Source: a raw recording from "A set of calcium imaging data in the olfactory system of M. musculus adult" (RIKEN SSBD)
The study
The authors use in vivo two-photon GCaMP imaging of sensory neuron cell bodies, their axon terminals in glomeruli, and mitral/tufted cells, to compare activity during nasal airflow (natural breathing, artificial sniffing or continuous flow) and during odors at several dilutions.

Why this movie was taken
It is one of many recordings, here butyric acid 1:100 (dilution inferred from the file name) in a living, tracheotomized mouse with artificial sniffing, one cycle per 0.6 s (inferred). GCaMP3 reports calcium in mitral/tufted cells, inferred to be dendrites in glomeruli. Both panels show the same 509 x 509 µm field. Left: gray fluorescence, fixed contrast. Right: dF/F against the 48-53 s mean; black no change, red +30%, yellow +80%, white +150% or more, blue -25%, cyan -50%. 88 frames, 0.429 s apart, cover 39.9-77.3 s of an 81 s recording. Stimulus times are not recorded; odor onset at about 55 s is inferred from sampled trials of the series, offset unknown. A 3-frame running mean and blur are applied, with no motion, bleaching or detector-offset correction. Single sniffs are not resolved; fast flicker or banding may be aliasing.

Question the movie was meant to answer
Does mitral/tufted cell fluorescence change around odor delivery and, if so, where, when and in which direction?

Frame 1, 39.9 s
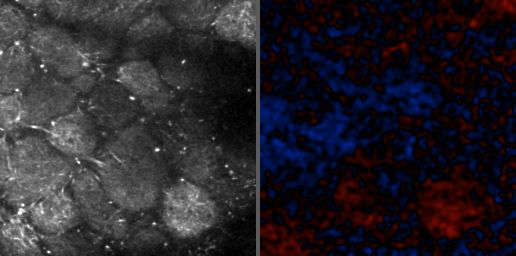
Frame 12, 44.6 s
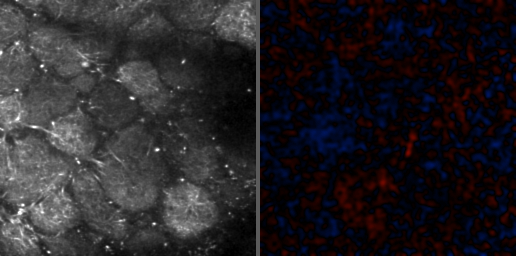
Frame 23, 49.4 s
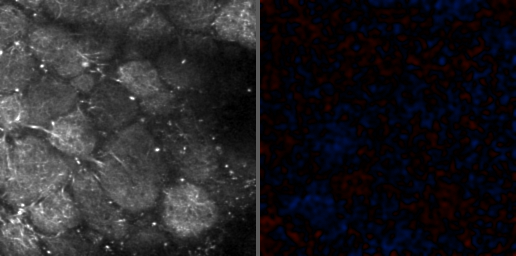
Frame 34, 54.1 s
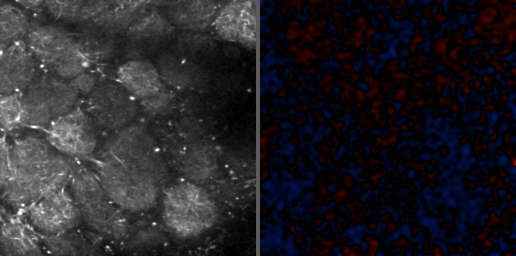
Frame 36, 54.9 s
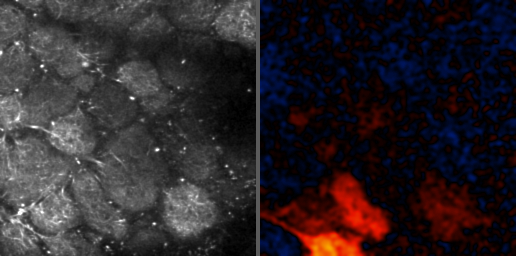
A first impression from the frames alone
The glomeruli that fluctuate most before odor seem to be those that later fall below reference. Seen: before odor, whole-outline shifts recur mainly in the narrow glomerulus, the one bordering the dim region, the bright round one, the far upper-edge one and the corner one. Each later goes below reference: the corner and far upper-edge ones during odor, the narrow and bordering ones strongly after it, the round one briefly at offset. Several strong, pure responders, such as the large trio partner, show little pre-odor fluctuation and only a weak undershoot. Established: calcium can only fall where there was baseline activity to lose. Inference: baseline fluctuation may mark airflow-driven or spontaneous drive, so a glomerulus's capacity for suppression might be predictable before any odor arrives. The notes treat the two phenomena separately.

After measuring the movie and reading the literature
Flicker before odor only loosely predicts later dimming
In one mouse, smell-centre spots that flicker more before an odor tend to dim more afterwards, but only loosely; in most of the named spots about half or more of the flicker is the breathing rhythm, and it weakens when a spot dims.

The tests that would settle this could not be run: no airflow-off movie, other odor, other mouse or faster scan was available. One test that could be run came out against a simple rule. Of 10 glomeruli with a clear pre-odor sniff rhythm, 7 later fell more than 5% below reference; so did 6 of 14 without it (p 0.24). At 10% and 20% the counts are 4 of 10 against 3 of 14, and 3 of 10 against 2 of 14.

The observation itself is partly right. Fluctuations of 0.7-2.8% exceed noise and their ranking repeats in three trials. Four of the five named glomeruli fall 22-34%, the round one only 3.5%. Over 24 outlines the rank correlation is 0.56, dropping to 0.45 with brightness, 0.36 (p 0.09) with brightness and excitation, and 0.41 (p 0.08) without the named five. For the rhythm alone it is 0.48, then 0.31 (p 0.14) given brightness. Assumed offsets leave the SD correlation at 0.45-0.61.

What flickers? A 0.6 s sniff sampled each 0.429 s should alias to 0.285 cycles per frame, and that is the peak. Phase across rows follows the scan delay. The line holds 43-69% of pre-odor variance in corner, far upper-edge, bordering and round, but 5% in narrow. It is glomerulus-specific, which argues against in-plane movement; axial motion was not measured.

What happens to the rhythm when a glomerulus dims? Six of the ten rhythmic glomeruli went below reference by more than 2%, in eight windows. In seven of eight the rhythm shrank more than mean fluorescence: corner to 0.17 of its earlier size at -26%, far upper-edge to 0.39 at -16%, bordering to 0.69 at -19%. Far upper-edge after odor is the exception (0.92 at -8%). Lower-left lost a third of its rhythm while above reference, so the change is not exclusive to suppression.

This fits loss of sniff-paced drive in those six. It does not separate inhibition in the bulb from weaker input, nor show mechanosensation, and fluorescence that does not report activity would also make rhythm shrink more than the mean. Narrow, left-edge and mid-right fall over 10% without a clear rhythm, so slow activity or drift must matter too.

The nearest paper opened, PMC13116878, already proposes basal activity as the reserve for graded decreases. The likely source, Iwata et al. 2017, was not opened. I keep this as a new case of a known kind, in one mouse with one odor and three repeats.

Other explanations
1. Brightness/offset. Line against brightness rho 0.73, 0.60-0.73 for assumed offsets 0-0.2; SD-depth stays 0.45-0.61 and line-depth 0.40-0.48 (p 0.02-0.05) over the same offsets. The true offset is unknown. Contributes 0.5; sole cause 0.15.
2. Sniff-locked movement. For: frequency and stable phase. Against: small in-plane drift, glomerulus-specific line, line falls and returns with fluorescence. Axial motion not measured. 0.07.
3. Selection of noticed cases. Without the named five p 0.08; counts not significant. Part cause 0.45.
4. Strong excitation masks suppression: rho falls to 0.36 with peak included, odor-period partial 0.07. Part cause 0.4.
5. Slow drift rather than rhythm: slow SD against depth partial rho 0.43, p 0.04; narrow and left-edge are almost all non-line. Part cause 0.4; drift may also bias the reference.
6. Shot noise: below 0.02, by split halves and trial repeats.

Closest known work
PMC13116878 (opened; passages): nearest. Same: stable glomerulus-specific basal activity, partly airflow-driven, said in discussion to enable graded decreases to odor. Differs: awake, ratiometric basal level; passages read show no per-glomerulus test against suppression. Left as new: a weak SD-depth association in one field and the loss of sniff line during suppression in 6 glomeruli.
PMC7378796 (opened; passages): sniff-locked OSN and M/T calcium without odor, and inhibitory odor responses; no link of the two in passages read.
PMC11908152 (opened; passages): suppressed M/T glomeruli, and a model in which spontaneously active inputs can be suppressed; no rhythm predictor in passages read.
PMC3610170 (opened; passages): sniff timing explains M/T glomerular fluctuations.
Iwata et al. 2017: not opened.

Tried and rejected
First colour decoding saturated near +28% and -25%; re-measured and final numbers use the corrected ramp. A check failed on syntax. Motion, duplicate frames and shot noise rejected as the main source. Frame 1 excluded. Post-odor undershoot alone: no correlation. Without the two small outlines: SD rho 0.63, line 0.50. Presence/absence tests at 5, 10 and 20% falls: all non-significant.
Processing: no projection. The 3-frame mean attenuates the sniff line and cannot create its frequency; the slow frame rate makes the alias, so the visible flicker period is not biological. The 48-53 s reference lies inside the pre-odor window and can shift depth when there is slow drift. Blur mixes neighbours at edges. The excerpt omits the first 39.9 s.

